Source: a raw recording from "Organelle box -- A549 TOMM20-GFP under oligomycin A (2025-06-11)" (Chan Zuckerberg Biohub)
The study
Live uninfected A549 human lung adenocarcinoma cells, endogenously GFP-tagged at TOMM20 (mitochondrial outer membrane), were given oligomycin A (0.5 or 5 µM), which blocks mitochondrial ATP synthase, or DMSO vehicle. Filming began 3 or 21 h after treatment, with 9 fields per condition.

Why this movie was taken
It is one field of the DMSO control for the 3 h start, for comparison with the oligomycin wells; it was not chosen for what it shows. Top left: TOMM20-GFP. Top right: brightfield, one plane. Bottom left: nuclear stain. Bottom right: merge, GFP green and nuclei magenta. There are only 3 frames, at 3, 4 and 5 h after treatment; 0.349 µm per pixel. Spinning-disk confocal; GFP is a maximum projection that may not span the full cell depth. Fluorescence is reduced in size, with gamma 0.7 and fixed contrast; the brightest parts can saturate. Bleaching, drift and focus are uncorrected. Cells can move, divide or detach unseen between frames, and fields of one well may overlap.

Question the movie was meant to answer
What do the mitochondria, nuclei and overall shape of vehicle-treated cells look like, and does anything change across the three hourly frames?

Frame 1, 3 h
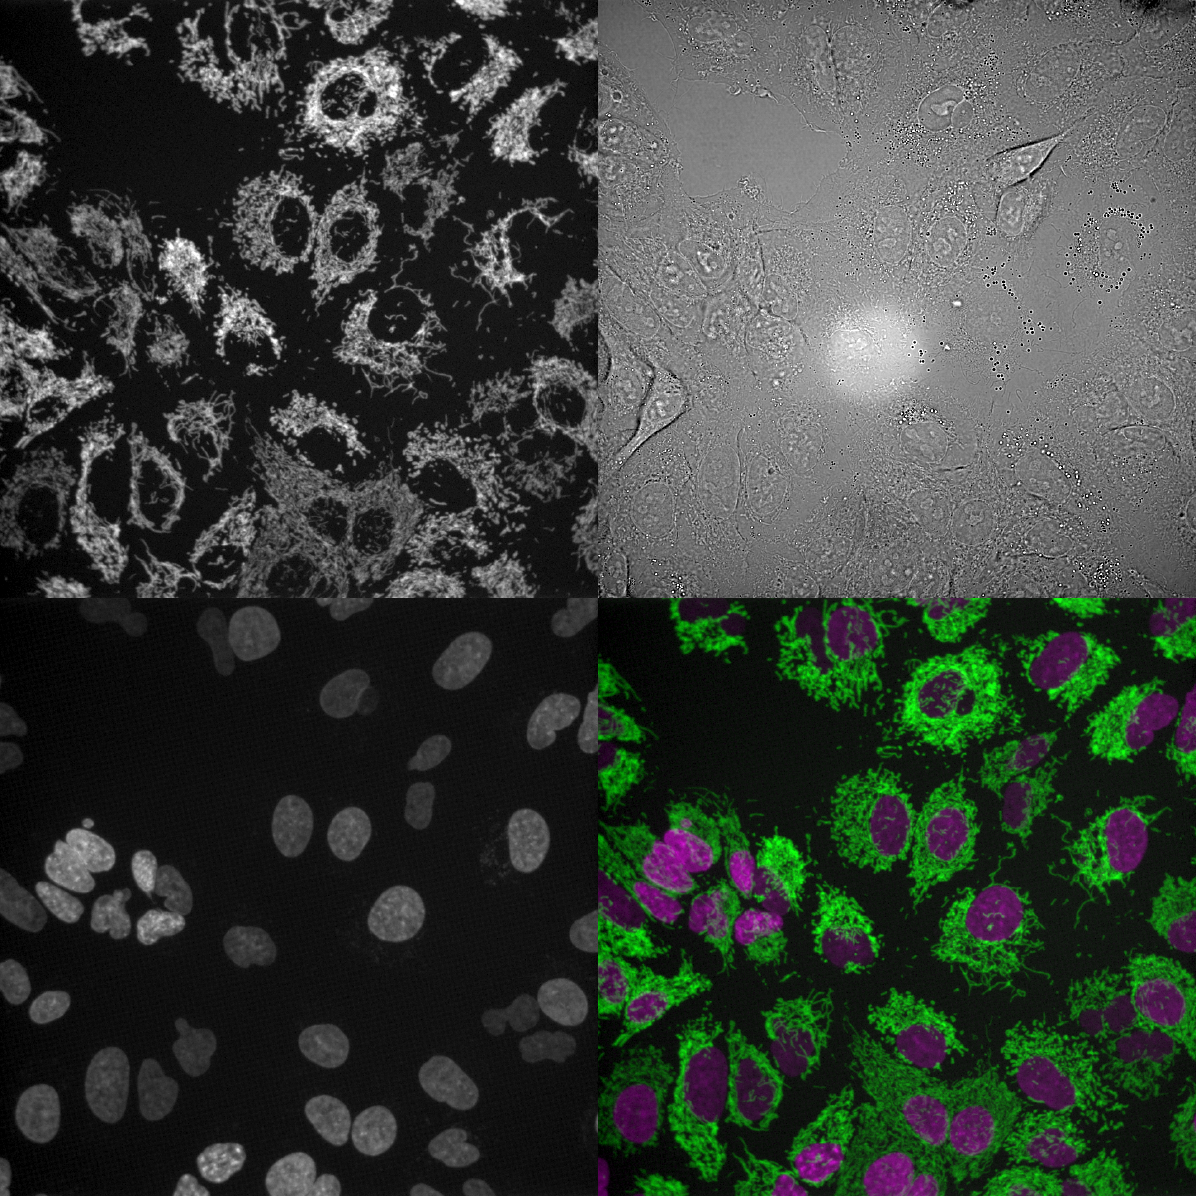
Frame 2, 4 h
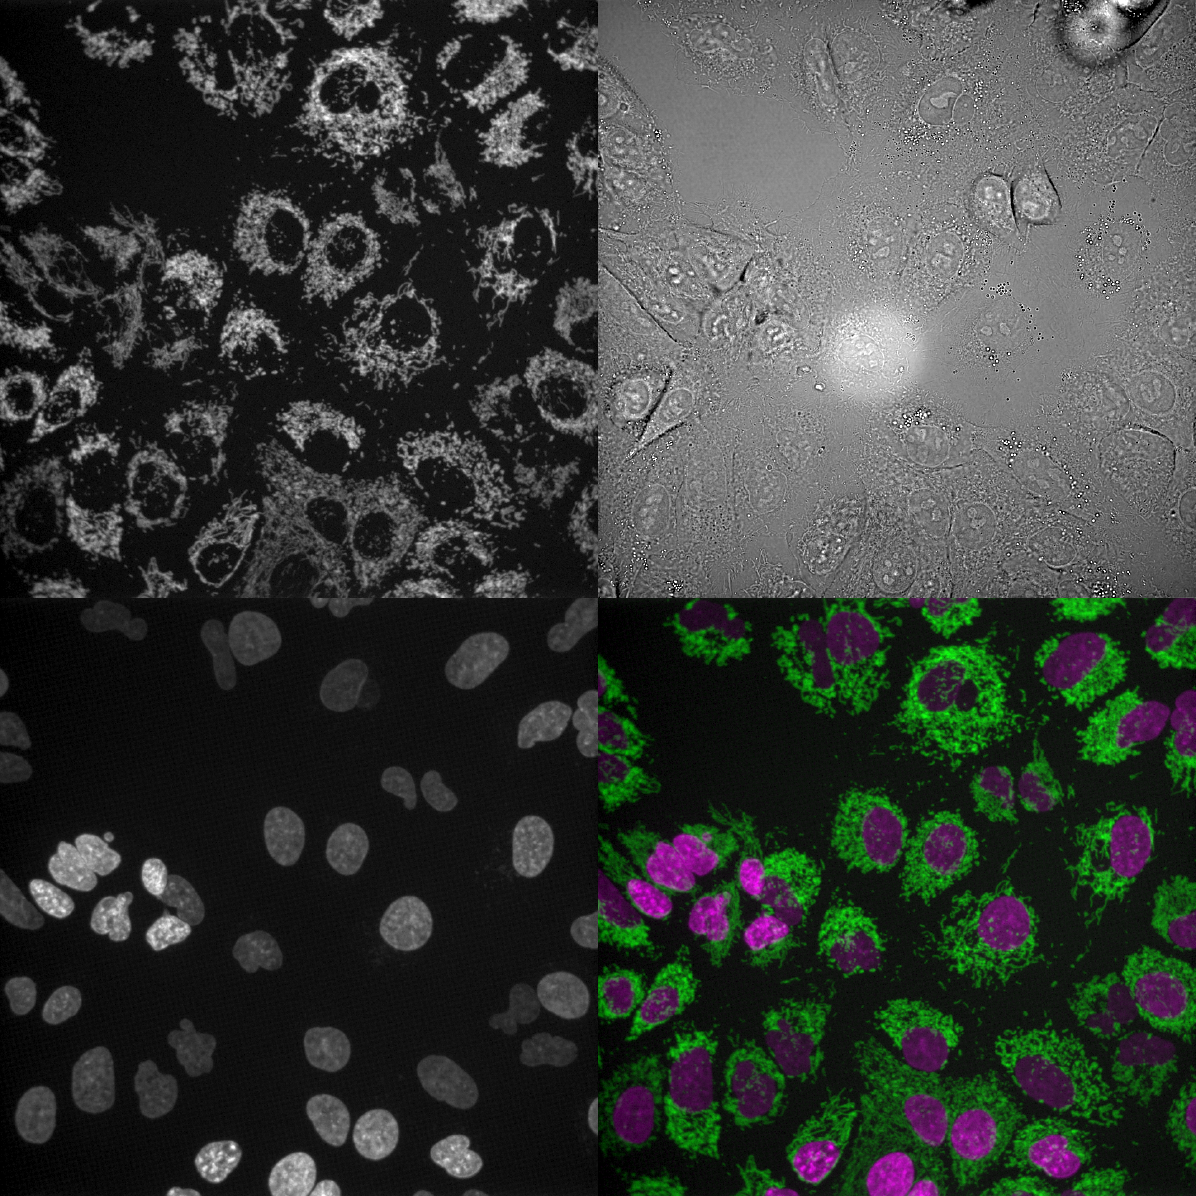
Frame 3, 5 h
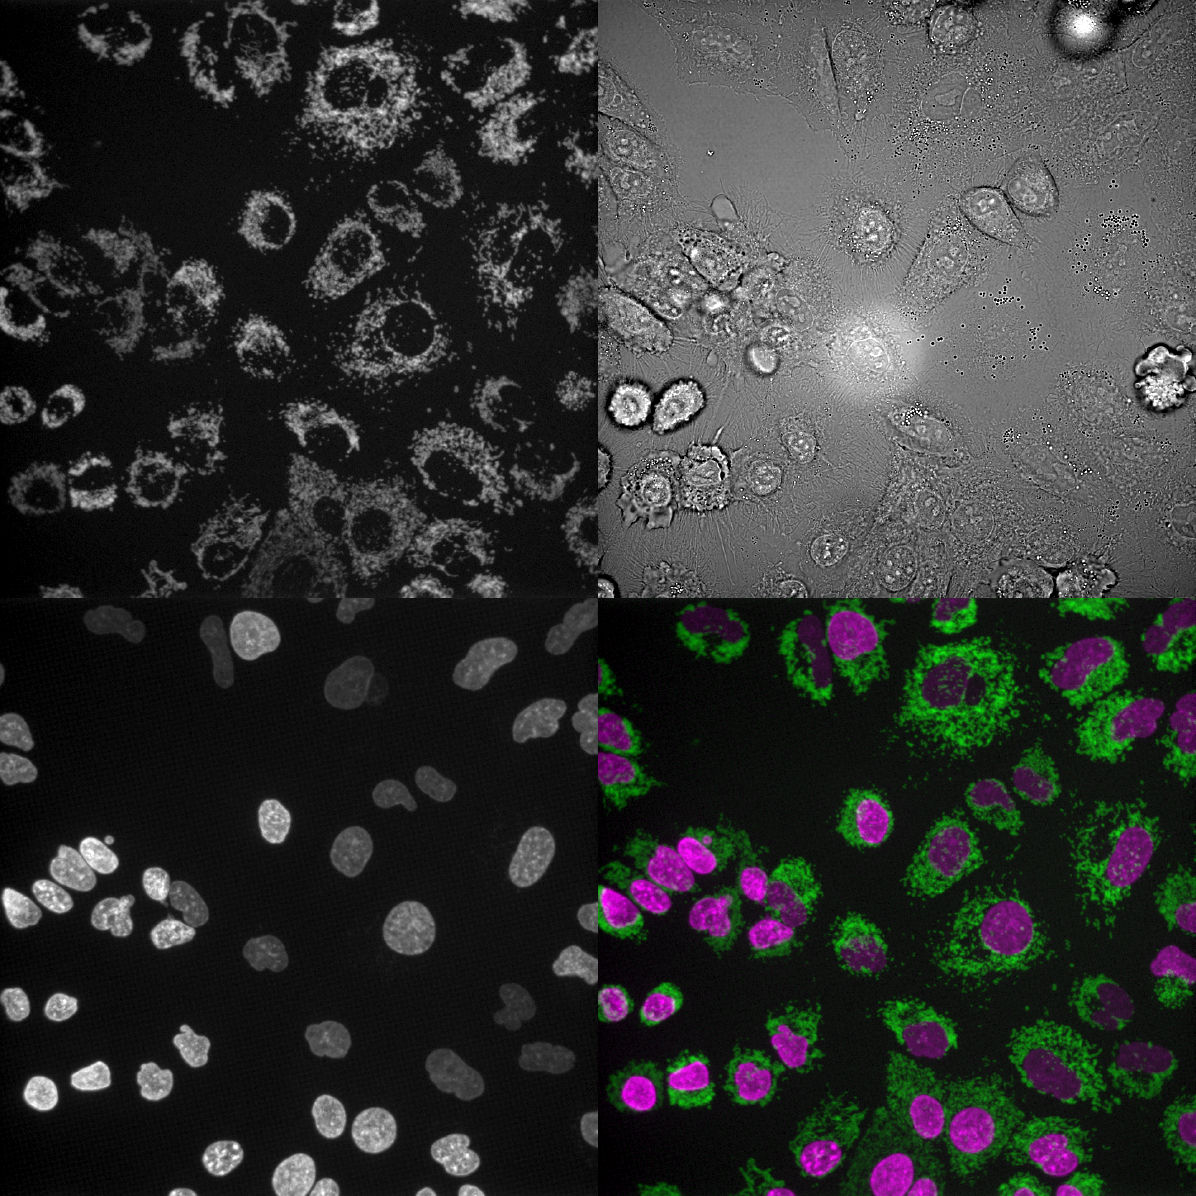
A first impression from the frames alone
Mitochondria shorten progressively in vehicle cells that stay spread. Frames: long peripheral threads at 3 h give way to rods at 4 h and mostly dots at 5 h while the cell outline and nucleus stay almost unchanged; the notes give median lengths of about 2.4, 1.9 and 1.4 µm. Knowledge: DRP1-driven fission increases under oxidative and light stress. Inference: fragmentation does not require rounding, and may be an earlier stress response. It directly threatens the use of this well as a baseline, since fragmentation is also an expected oligomycin phenotype.

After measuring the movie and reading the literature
Mitochondria in untreated control cells shorten during filming
In lung cancer cells given only the drug solvent, peripheral mitochondria became shorter over two hours of filming in 13 of 15 measurable cells whose nuclei had not shrunk, and a separate solvent well first filmed at 21 hours showed the same in 16 of 22, which points to something in the filming session whose cause was not tested.

First, what is missing: no field was left unlit or filmed first at 5 h, no light dose was varied and fission was not blocked. The one dose proxy, a strip filmed in two overlapping fields, did not shorten more than the rest. Cause is therefore untested.

The change itself is seen. At 3 h many flat vehicle cells carry long mitochondrial threads at the edge of the network; by 5 h these are mostly short rods and dots. The named cell stays flat in brightfield, its nucleus about 9% smaller. Among cells whose nuclei did not shrink, mean peripheral length fell in 13 of 15, by 0.55 µm (cell bootstrap 0.28 to 0.78). It fell at both steps in 10 of 15, so 'progressive' holds for most rather than all. In the named cell the upper lengths drop only in the second hour.

Fading can make threads look broken. I dimmed and noise-loaded the 3 h frame to match 5 h: this lowered 8 of 15 cells, as chance would, and 14 of 15 cells at 5 h lay below their own faded value. Blur did not shorten them either. The maximum projection could still hide thread segments that move out of range; brightfield threads offer only qualitative support. Two cruder metrics missed the effect, and the reader's exact lengths depend on threshold.

All four other vehicle movies agree in direction at the middle setting: 9 of 11, 9 of 12, 3 of 4 and 16 of 22 cells. None is individually below p=0.05 there, and one, 002000, shows no change at the loosest setting. That field also overlaps the main one, so the evidence is two wells.

The 21 h vehicle well is the informative comparison. Its mitochondria begin long at first frame, then shorten during its own filming, with 1 of 29 nuclei shrunk. This points to the imaging session rather than hours in solvent, and shows that rounding is not required. Light is the leading candidate, since blue light shortens mitochondria through DRP1 in retinal cells (PMC6277708). Stage temperature or medium could do the same, a caution given in PMC12738901. DRP1 is not implied: uncoupled mitochondria can shorten without fission (PMC5762872, abstract). Hourly frames do not show whether shortening comes before rounding in a cell.

The oligomycin 5 µM field is already short at first frame, so first frames are the safer baseline. The record reports no results and no paper was found. The biology is a familiar stress response; the value is practical.

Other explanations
(1) On-stage environment (temperature, CO2, evaporation): same session-linked onset and would explain the absent overlap effect; not separable. About 25%.
(2) DMSO or handling at treatment: 21 h vehicle cells are long at first frame and shorten only during filming; two wells only. About 5%.
(3) Artefact of bleaching, focus, projection or threshold: fading and blur do not reproduce it; projection loss is not excluded and 002000 vanishes at one setting. About 10%.
(4) Only part of contraction or death: 11 of 41 linked nuclei in the main field shrank below 0.75, but flat cells shorten (13 of 15). About 5% as sole cause; flat cells may contract after filming.
(5) Session-linked but some other cause, such as dye toxicity building up: about 5%.
Mechanism rival within any of these: depolarised mitochondria can shorten without fission, so DRP1 is not implied.

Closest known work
Nearest: PMC6277708 (opened, passage read). Blue light for 12 h shortened tubular mitochondria into dots in R28 retinal cells and Mdivi-1 kept them long. Same change; differs in cell type, continuous light, a controlled light dose and a tested DRP1 role. What is left as new here: the same shape change in vehicle cells of an hourly, three-frame TOMM20-GFP series, cause untested.
PMC10691360 (opened, passages): chlorin-e6 plus light shortened HeLa mitochondria in about 2 min; unsensitised controls unchanged for 60 s. Same readout; added sensitiser, much faster.
PMC11853634 (opened, passages): imaging light altered fibroblast mitochondrial shape; pearl-necklace form, red dyes only.
PMC12738901 (opened, passages): light dose delays mitosis and alters cell size, near-UV worst; warns that temperature or medium can mimic it. No mitochondrial shortening in the passages read.
PMC11567556 (opened, passages): low-dose imaging light alters mitochondrial and ROS genes in enteroids; no morphology in the passages read.
PMC5762872 (not opened, abstract): uncoupled mitochondria shorten without fission.

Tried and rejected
Skeleton N50 of all objects: dominated by merged networks, insensitive. Global ridge-elongation score: barely separates oligomycin from DMSO. Overlap strip as double-dose test: no excess shortening, and not clean. Brightness ratio between the two views of the strip as a bleaching estimate: dropped, it runs from 0.9 to 0.66 across x, so uneven illumination dominates. Object-level bootstrap intervals: replaced by per-cell counts and cell bootstrap. Per-object brightfield length: not attempted, focus changes. Oligomycin 0.5 µM movies: not opened (limit of five).

